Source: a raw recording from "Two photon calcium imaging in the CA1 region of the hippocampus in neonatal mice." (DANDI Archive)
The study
The authors image CA1 in unanaesthetised, head-fixed mouse pups 5 to 12 days old, in most sessions recording spontaneous movements too, to ask how the activity of pyramidal cells and inhibitory interneurons relates to the pup's own movements and whether that changes with age.

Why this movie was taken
It is one of many recordings of spontaneous activity across ages and was not chosen for what it shows, so it may be uneventful. Postnatal day 12, upper part of the pyramidal cell layer. One grey panel: GCaMP6s, virally expressed in both pyramidal cells and interneurons (no marker separates them here); brightening reports calcium rises. The clip is an excerpt of about 59 s, 168 frames about 0.36 s apart, each an average of 3 raw frames, so fast events are blurred. Pixels are nominally 1 µm. Motion-corrected by the authors, edges trimmed, lightly smoothed, fixed contrast; bleaching not corrected. Body movements can shift the focal plane. No stimulus. Recorded movements: startles at 0.5 and 57.5 s; twitches at 7.8, 15.2, 21.0 and 40.1 s.

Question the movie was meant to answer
Which cells change in brightness during spontaneous behaviour, when, and do these changes bear any relation in time to the pup's movements?

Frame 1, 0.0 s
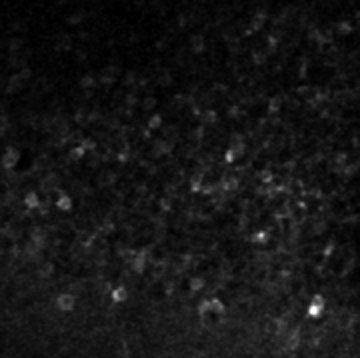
The tissue is the upper pyramidal layer of CA1 in an awake 12-day-old pup, where excitatory pyramidal cells are packed alongside scattered interneurons that inhibit their somata and dendrites. When a neuron fires, voltage-gated channels admit calcium, which binds GCaMP6s; the sensor brightens over a few hundred milliseconds and decays over a second or more, so bursts register better than single spikes. From other work, early in the first postnatal week twitches and startles send sensory feedback that drives CA1 activity, and this coupling weakens toward the second week as perisomatic inhibition matures. The recording asks whether any such link remains at this age.

At the outset most of the network is quiet or weakly labelled. Several somata appear as dim rings, because GCaMP sits in cytoplasm and is largely excluded from the nucleus, and faint texture between them is probably dendrites and axons. One soma is far brighter, with an intense patch at one end of a ring, and a few others carry smaller bright spots. A single frame cannot separate ongoing calcium elevation from heavy expression or overlapping cells, nor identify cell types. The first startle comes at 0.5 s, so this brightness precedes it and serves as the baseline.

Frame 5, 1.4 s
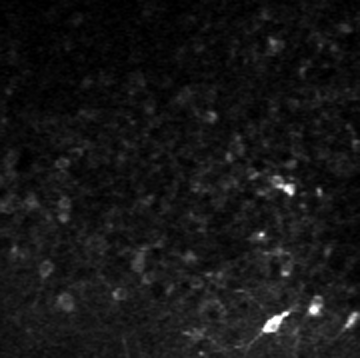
The pup startles at 0.5 s, and within about half a second a small set of neurons fires together. A large spindle-shaped neuron shows only a faint outline at 0.7 s, then is intensely bright by 1.1 s, with thin processes from both ends. A small cluster of somata higher up ignites on the same schedule, an elongated cell at the edge follows within one more frame, and an oval soma near the bright patch begins to rise. Jumps this steep suit GCaMP6s after a burst of spikes.

Most of the layer does the opposite. An arc-shaped soma and several rings that were bright at the start dim in place over about a second, as expected when calcium is cleared. The fixed pattern of somata and dark nuclei stays put, so largely the same tissue is being sampled; a sideways smear at 1.4 s shows that the brain does jitter, and a slight change of depth cannot be excluded.

The spindle cell is probably an interneuron, judging by its size and bipolar dendrites, but shape alone cannot prove it. The patch itself does not brighten, so it offers no evidence yet of a startle response.

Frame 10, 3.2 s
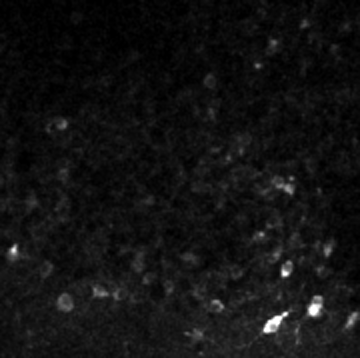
The network now shows staggered changes in single cells rather than a shared burst. The somatic cluster that lit up after the startle fades in place by about half over nearly two seconds, and the edge cell fades too; such gradual loss suits calcium being cleared while GCaMP6s unbinds it. Other neurons rise as these fall: a soma at the far side brightens by 1.8 s, the oval soma near the bright-patched cell climbs from 1.1 s to a peak near 2.8 s, small groups appear by 2.5 s, and a ring beside the spindle cell only at 3.2 s. No new movement is recorded here, so the later onsets, 1 to 3 s after the startle, are more likely spontaneous firing or delayed activity than direct feedback; the oval cell, which began within a second, could belong to the startle response.

The texture between somata dims while the underlying pattern of cells and dark nuclei holds its place, so the layer as a whole is probably quieting. The spindle cell's soma stays at the display's ceiling, hiding any decay, although its processes already dim, which suggests that its calcium is past its peak.

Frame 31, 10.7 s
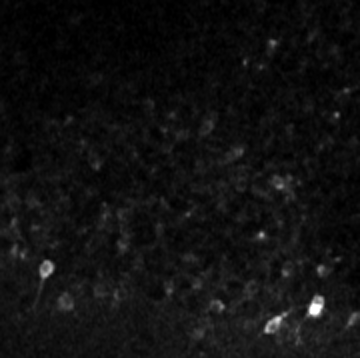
The spindle cell behaves like a neuron that fires, recovers and fires again. Its soma drops from the display's ceiling to a dim ring by 7.1 to 7.8 s while its outline stays put, begins to brighten at 8.2 s, peaks by 8.9 s and is fading by 10.7 s. Decay and recovery within a fixed outline mark these as calcium transients, and make a firing response to the startle credible.

The second rise starts within about 0.4 to 0.7 s of the 7.8 s twitch, and several cells share that window. The oval soma, which had faded after the startle, relights at 8.2 s; the ring beside the bright patch doubles at 8.5 s; a soma on the far side, faint at 3.2 s, ignites with its process; and the edge cell brightens weakly. The spindle, oval and edge cells had all risen after the startle as well, so a small group may be recruited at both movements. Sensory feedback or shared network input could do this, but two movements cannot exclude coincidence.

Other cells keep their own timing: a compact soma brightens by 4.3 s without any recorded movement, then declines slowly with smaller flares.

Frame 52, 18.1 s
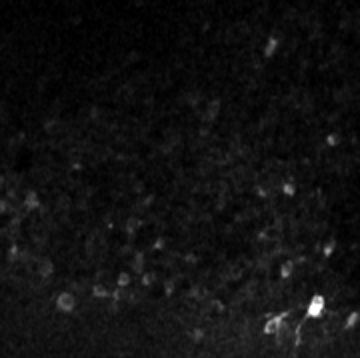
The spindle cell goes through a third cycle, again paired with a twitch. Its soma decays to a dim ring by 14.2 s, is slightly brighter at 15.6 s, just after the 15.2 s twitch, and is intense by 16.0 to 16.4 s before fading again. The same companions return with it: the oval soma ignites at 16.0 s and is already dimming by 17.1 s, and the edge cell climbs more slowly, to a peak near 17.4 s. A small soma at the layer's lower margin, which had also risen after the startle, fires at 16.0 to 16.7 s. Two twitches and a startle now precede rises of this group, which strengthens a movement link, though three pairings could still reflect a similar intrinsic rhythm.

Recruitment is selective. The far-side soma with a process peaks near 11.5 s and keeps decaying through the twitch, so its earlier rise was probably not a reliable twitch response. A star-shaped soma on the far side fires at 14.2 s, before the twitch. The ring beside the bright patch nearly disappears, then ignites only at 17.4 s, about 2 s after the twitch, while the patch stays at the ceiling; probably two overlapping cells are involved.

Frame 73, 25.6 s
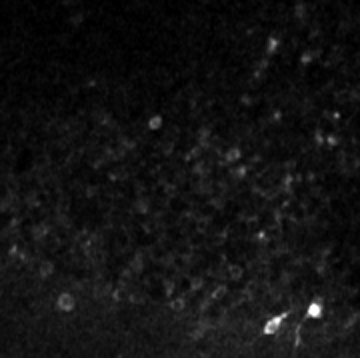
The spindle cell fires a fourth time, again straight after a recorded movement: its soma is a dim outline at 21.0 s, the moment of the twitch, has doubled by 21.3 s and is intense with its dendrite by 22.4 s. Its rises had come about 7 to 8 s apart, but this one comes after only about 5.5 s, as the twitch itself came early, which weakens the fixed-rhythm explanation. The edge cell rises in the same frame, peaks by 21.7 s and is nearly gone by 25.6 s, whereas the spindle cell jumps again at 24.2 s with no movement recorded and stays bright, so it keeps firing. Sensory feedback, or arousal common to movement and CA1, could drive the shared onset.

The other companions do not follow this twitch directly. The ring beside the bright patch holds a plateau through it and flares only at 22.4 s, 1.4 s later; the oval soma peaks at 20.3 s, before the twitch, and decays through it; the lower-margin soma gives at most a weak flicker. Most of the layer is unmoved. Other somata brighten at 24 to 25.6 s without a recorded movement, consistent with sparse spontaneous firing.

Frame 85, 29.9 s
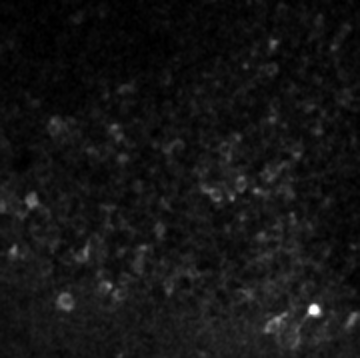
The movement-linked cells now also fire without a recorded movement, which weakens the twitch link built up so far. The spindle cell was fading at 25.6 to 26.0 s, intensifies to a peak at 26.3 to 27.0 s, more than 5 s after the last twitch, then decays over about 3 s to a dim outline. That late gain shows renewed firing, not just slow clearance of calcium from the 21.0 s response. The edge cell stays faint through that peak and brightens only at 27.7 s, as the spindle cell falls, so the two need not share one drive.

A star-shaped soma with tapering processes, next to the spindle cell, lights up at 26.3 s together with it and fades slowly in place. It is not the far-side star-shaped soma that was active at 14.2 s; that one relights separately, at 29.5 s. Elsewhere an oval soma decays by 27.4 to 27.7 s, while a small group of rings in mid-layer brightens at 29.1 to 29.9 s and the layer's texture slowly gains. This turnover is probably mostly sparse intrinsic network activity, although undetected movements or changes in arousal remain possible.

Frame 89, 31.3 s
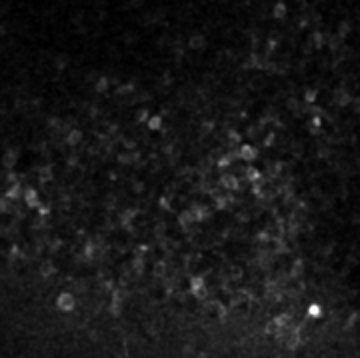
The pyramidal layer enters a loosely synchronised burst, with no movement recorded. Somata brighten across the layer between 30.6 and 31.3 s, about three times as many as in a usual moment, and the texture between them gains as neighbouring dendrites and axons join. An oval upper soma jumps at 30.6 to 30.9 s, mid-layer somata follow, and one deeper in the field stands out only at 31.3 s. Onsets spread over several hundred milliseconds suit shared excitatory drive recruiting cells one after another. In other work at this age, CA1 bursts are large and frequent, outlast the onset of effective inhibition and recruit nearly random sets of pyramidal cells [PMC9762703], so different cells lighting up from one moment to the next need no shift of tissue.

The mid-layer rings bright at 29.9 s soften at 30.6 s and are mostly gone by 30.9 s, quicker than usual for GCaMP6s, so a brief jitter may add to this. The wider pattern of somata and dark nuclei nevertheless keeps its place.

The movement-linked group stays out: the edge cell fades gradually, and the spindle cell shows no new rise.

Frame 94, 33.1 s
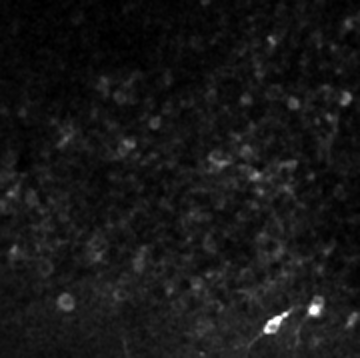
The spindle cell fires again with no recorded movement, about 12 s after the last twitch and well before the next, at 40.1 s. Its soma is dim to 32.3 s, partly lit at 32.7 s, and at the display's ceiling with bright processes by 33.1 s. The ring beside the bright patch and the edge cell rise in that same frame. Movement is therefore not required for this group's activity; shared network input or unscored arousal could recruit all three.

The group ignites as the layer-wide burst winds down, so the burst itself may be the trigger, perhaps with a delay, or the group may follow a network state that begins when the burst ends. A change of depth is an unlikely cause: the spindle cell's outline was already visible in place, and the surrounding pattern of somata hardly changes as it jumps.

Several somata from the burst, including the deeper one and an upper oval cell, dim in place over about 1.5 s, as calcium clearance predicts. This confirms that they had fired.

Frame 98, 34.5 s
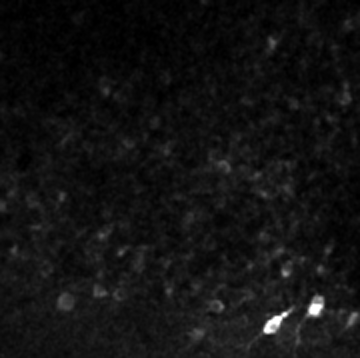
The spindle cell probably keeps firing while the wider network falls quiet: its soma stays at the display's ceiling for 1.4 s and its shrinking nuclear shadow hints at further calcium gain, though saturation hides the true course. The bright-patched pair strengthens with it, as the ring keeps climbing and the saturated area spreads into it by 34.5 s. With no movement recorded, this fits sustained shared drive or unscored arousal.

Mid-layer somata dim gradually in place, as expected when calcium clears after a burst, and the texture between them falls back close to its quiet level. Against that decline, the oval soma near the patch appears at 33.4 s, is strongest around 33.8 s, then begins to fade, a brief firing episode; it joined the spindle cell after earlier movements too, and here does so without one. A cup-shaped soma near the spindle cell emerges at 33.8 s.

The large far-side ring dims along with the layer. A slow fall in its own calcium is the simplest reading, since the surrounding landmarks keep their place.

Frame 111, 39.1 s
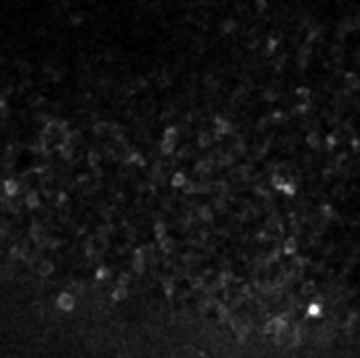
The movement-linked cells now shut down together, well before the 40.1 s twitch. The spindle cell's soma leaves the display's ceiling by about 35.2 to 35.9 s and is dim by 37.0 s, falling by half in roughly 1.8 s within a fixed outline, which suits calcium clearance once firing stops. The ring beside the bright patch fades on a similar schedule. The edge cell first makes a second small rise, near 35.5 s, and then declines. The compact patch keeps its saturated core, further supporting a second, overlapping bright structure.

Other neurons fire singly: a compact ring near the large far-side cell peaks around 35.9 s, as does a small mid-layer soma that then dims over about 3 s, and the cap-shaped soma near the spindle cell jumps at 36.3 s and is already fading by 37.0 s.

From 38.4 s many mid-layer rings and the texture between them brighten, led by a pair of somata, and about twice the usual number of cells is rising by 39.1 s. This is probably a second network burst; it precedes the twitch by more than 1 s, so feedback from that twitch cannot be the cause. The spindle cell stays dim through it.

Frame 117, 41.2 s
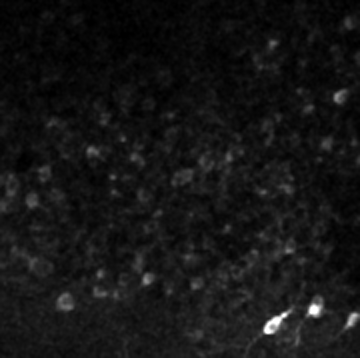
The spindle cell fires again right after a twitch, its steepest pairing yet: its soma is a dim outline at 40.2 s, about 0.1 s after the 40.1 s twitch, and at the display's ceiling with processes lit by 40.5 s. The small soma at the layer's lower margin, which also fired after the startle and the 15.2 s twitch, ignites in the same frame. The ring beside the bright patch joins by 40.9 s, and the edge cell, faint until then, is bright by 41.2 s. This order could mean successive recruitment or a slower calcium build-up in the later cells. All five recorded movements so far have been followed within a second by a spindle-cell rise, so a link is credible, though its movement-free firing suggests shared sensory or arousal input rather than a dedicated twitch signal.

The rest of the network mostly does not join: the burst that preceded the twitch winds down, and the mid-layer pair bright at 39.1 s fades in place. Because the twitch falls within that burst, the burst is an alternative trigger. Blurring at 39.8 s suggests a brief tissue jitter just before the twitch, but the field is steady while the spindle cell ignites.

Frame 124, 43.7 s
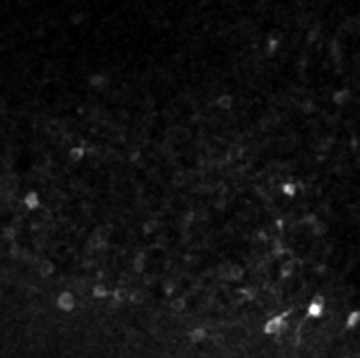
The movement-linked cells now recover from their response to the 40.1 s twitch. The spindle cell's soma stays near the display's ceiling until 41.9 s, then fades in place with its dendrites to a moderately bright rim by 43.7 s, as expected when firing stops and calcium is cleared. The lower-margin soma and the ring beside the bright patch also dim, while the patch keeps its saturated core. The edge cell peaks only at 41.6 to 41.9 s, so it again lags the spindle cell, through later recruitment or slower calcium handling.

The wider network quiets, as mid-layer rings and the texture between them fade to near their lowest level. Against this, the far-side star-shaped soma lights up by 41.6 s, dips by 43.0 s and rises again at 43.7 s, and one of the mid-layer pair rises by 41.6 s, dips, then is brightest at 43.4 s. Paired rises like these suggest renewed firing rather than one slow transient. Both begin about 1.5 s after the twitch, so they are probably not direct feedback.

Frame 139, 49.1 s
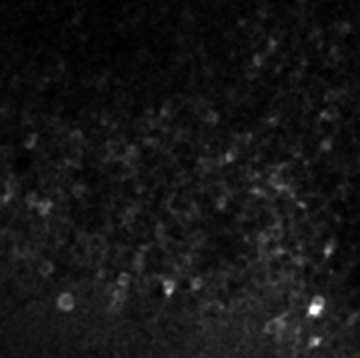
The movement-linked cells wind down, while others fire singly with no movement recorded. The spindle cell's soma and process remain moderately bright until about 46.6 s, with small regains on the way, then dim in place to a faint outline by 49.1 s. That plateau, long after the 40.1 s twitch, suggests low-rate firing continued before calcium was cleared. The edge cell fades earlier and is almost gone.

The far-side star-shaped soma peaks at 44.8 s, its process briefly visible, then fades over more than 3 s, a clear transient. A small ring near the layer's lower margin lights up at 45.2 to 45.5 s and dims by 47.3 s; its sharp return at 48.0 to 48.3 s is probably renewed firing. A teardrop-shaped soma with a thin process rises from 48.3 s.

By 49.1 s a layer-wide burst is under way: roughly a fifth of the somata are brightening at once, and the texture between them rises with them. The ring beside the bright patch and a soma below it brighten with this burst, without the spindle cell, so the ring's coupling to the spindle cell is not fixed. The patch's process is hard to see here, so a small focus change may accompany the burst.

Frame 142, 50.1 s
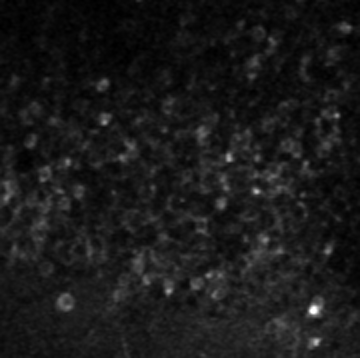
The pyramidal layer is in its strongest burst so far, loosely synchronised and with no movement recorded. More than a fifth of its somata are climbing around 49.4 s. An oval mid-layer soma is clearly brighter by 49.4 s and then dims slightly in place, as a small paired profile at the layer's lower margin lights up. A compact mid-layer spot strengthens through 49.8 s, and two upper somata stand out by 50.1 s. Onsets spread over about 1.5 s suit shared excitatory drive recruiting cells one after another more than a single synchronous volley, as expected of the burst-prone CA1 network at this age [PMC9762703].

The spindle cell does not join: its outline is faint and soft. The ring beside the bright patch dims, so its rise was brief, and the edge cell is barely visible. The patch's saturated core shrinks too. This group therefore seems to follow a different drive from the wider layer, and may even be suppressed during it.

The faint outline and missing patch process leave room for a slight change of focus, but the fixed pattern of somata and dark nuclei is still in place, so firing explains most of the brightening.

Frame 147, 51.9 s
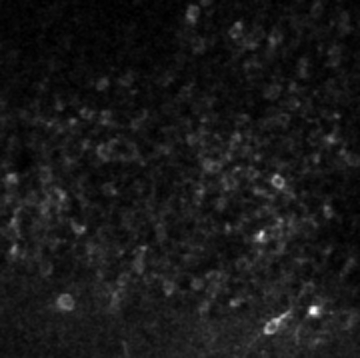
The spindle cell begins firing again with no movement recorded, almost 12 s after the last twitch and 5.6 s before the startle at 57.5 s. Its soma is a soft haze through 51.5 s, then a crisp bright ring with a lit dendrite at 51.9 s. A mid-layer ring and a compact soma nearer the spindle cell brighten at the same moment, so the three may share a drive. The ring beside the bright patch instead fades from view, again showing that its coupling to the spindle cell is loose. As at 33.1 s, the spindle cell ignites while a layer-wide burst is subsiding.

Refocusing may add a little, since the spindle cell's outline was soft and the patch's process emerges around the same time. Whether the spindle soma climbs further or decays in place will show how much is calcium.

The preceding burst winds down. An oval mid-layer soma and the soma below the patch, which had flared again at 50.1 s, fade in place over one to two seconds, as calcium clearance predicts, while a cup-shaped far-side soma peaks late, near 50.8 s, and then dims.

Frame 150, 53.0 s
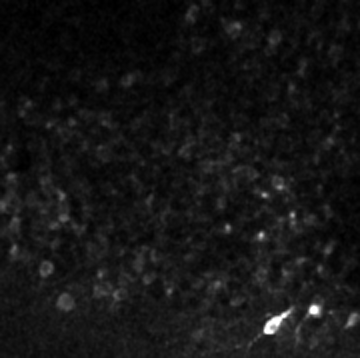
The spindle cell is firing, which settles the question left at 51.9 s: its soma climbs to the display's ceiling by 52.3 to 52.6 s and its nuclear shadow shrinks by 53.0 s, while a thin beaded process lights up at the opposite pole. The edge cell follows again, faint at 52.3 s and clearly bright by 53.0 s. No movement is recorded, and the startle is still 4.5 s away, so this pair is again active without a twitch, probably through shared network input or unscored arousal.

The mid-layer ring and compact soma that brightened with the spindle cell now dim as it climbs, so the shared drive suggested earlier looks weaker, or at least brief.

The rest of the layer quiets as the burst fades, its texture losing most of the gain. A far-side ring, the soma that was active around 11 s, appears at 52.3 s and is still visible at 53.0 s. Small bright spots emerge one after another from 52.6 s; these could be brief firing of small somata or calcium in dendrites passing through the plane.

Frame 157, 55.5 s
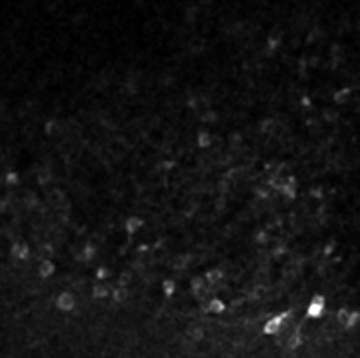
The spindle cell stops or slows its firing about 3 s before the 57.5 s startle, while its neighbour takes over. Its soma stays at the display's ceiling until 54.0 s, then fades in place to a bright rim by 55.5 s, its beaded process fading too, as calcium clearance predicts. The ring beside the bright patch rises from 54.7 s and the saturated area enlarges, opposite to the spindle cell, so this pair sometimes fires out of step. The edge cell makes a small second rise near 55.1 s, also against the spindle cell's decline.

Elsewhere neurons are recruited singly with no recorded movement. A compact soma on the far side ignites at 53.3 s and decays over 2 s; a triangular mid-layer soma with a descending process builds from 53.7 s to about 55.1 s; two somata at the layer's lower margin light up at 55.1 s. These staggered onsets suit sparse intrinsic activity, not sensory feedback.

The small bright spots fade by 54.7 s as a cluster of rings brightens near the uppermost ones, a further local change of active cells within an otherwise steady field.

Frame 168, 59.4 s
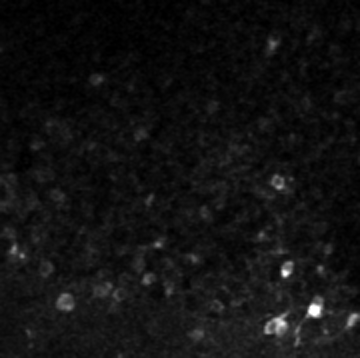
The spindle cell fires again around the last startle, but weakly. Its soma keeps decaying until about 57.6 s, just after the 57.5 s startle, then brightens with its dendrite from 57.9 s to a peak at 58.3 s, and holds a lower plateau to 59.4 s. The edge cell rises in the same frame and is brightest around 58.6 s, and the small soma at the layer's lower margin ignites by 58.3 s, as it did after three earlier movements. All six recorded movements have now been followed within a second by a spindle-cell rise, yet at least three rises came without one, so shared sensory or arousal input fits better than a strict movement signal.

The ring beside the bright patch fades through the startle and only partly returns by 59.4 s. The oval soma above it, absent at 56.9 s, is visible at 57.6 s and climbs in a second step to 59.4 s, which suggests continued firing; its first onset is too close to the startle to order.

Most of the layer quiets. A mid-layer ring and a soma pressed against the spindle cell appear abruptly at 59.4 s, probably single cells firing, while the large far-side ring brightens gradually.

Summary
In upper CA1 at postnatal day 12, pyramidal cells and interneurons fire spontaneously; calcium enters with spikes, brightens GCaMP6s, then is cleared over about a second or more. Most activity was sparse: single somata jumped and decayed at their own times. The layer also entered three loosely synchronised bursts, near 30.6 to 32.7, 38.4 to 40.5 and 48.3 to 51.5 s, and was already bright when the clip began. None of these bursts started at a recorded movement. In other work, CA1 bursts are large and frequent at this age and recruit nearly random sets of pyramidal cells [PMC9762703].

The most active neuron was a spindle-shaped cell, probably an interneuron. Its rises began near 0.7, 8.2, 15.6, 21.3, 24.2, 26.3, 32.7, 40.5, 51.9 and 57.9 s, and it usually fell by half in about 1.8 s within a fixed outline, so these are mainly calcium transients. The pattern of somata and dark nuclei kept its place throughout and showed no jump at the movements. The startle brought a brief sideways jitter, and at 0.0 and about 50 s the spindle cell's outline was faint, so small focus changes there cannot be excluded.

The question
Partly answered. Each of the six movements was followed by a spindle-cell rise, clear within about 0.3 to 0.8 s. With ten rises in 59 s, randomly placed movements almost never matched all six (about 1 in 20,000 trials); because this cell was singled out among hundreds, the true confidence is lower but still good. The edge cell also rose, more variably, after all six. An oval soma rose around four (0.5, 7.8, 15.2, 57.5 s), and a small soma at the layer's lower margin after four (0.5, 15.2, 40.1, 57.5 s). Movement is not required, since the spindle cell also rose near 24.2, 26.3, 32.7 and 51.9 s. The layer as a whole showed no response: the share of cells rising after movements was within its usual range. A movement link in a few cells is thus well supported in this clip. Its cause, sensory feedback, arousal or shared network input, is unresolved, and cell types cannot be assigned.

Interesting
1. The edge cell often brightens or peaks after the spindle cell (27.7, 41.2, 53.0 s), yet begins with it at others (21.3, 33.1, 57.9 s). Shared input with different thresholds, or slower calcium handling, could explain this. Moderate confidence in the variable lag, low in the cause. Test with faster imaging, an interneuron marker and paired recordings.

2. The spindle cell stays dim while the layer bursts and ignites as the burst subsides (0.7, 33.1, 40.5, 51.9 s). It could be recruited by the burst with a delay, help to keep pyramidal cells quiet afterwards, or follow a different brain state. It did not start the last decline, which began near 50.8 s, before it fired. The 0.5 and 40.1 s movements fall within bright periods, so burst and movement are partly confounded; the 7.8 and 21.0 s twitches do not. Low to moderate confidence. Test with a static red marker and volumetric imaging, then silence the cell.

3. The compact patch keeps a saturated core throughout, while its adjoining ring flares independently. Its unsaturated fringe does vary, dimming near 1, 15, 40 and 51 s and recovering over the next second or two. It may be a separate overlapping cell with heavy expression or persistent firing. Fairly confident that it stays bright; saturation hides the size of its fluctuations, so the cause is open. Test with lower gain, a depth stack and electrical recording.

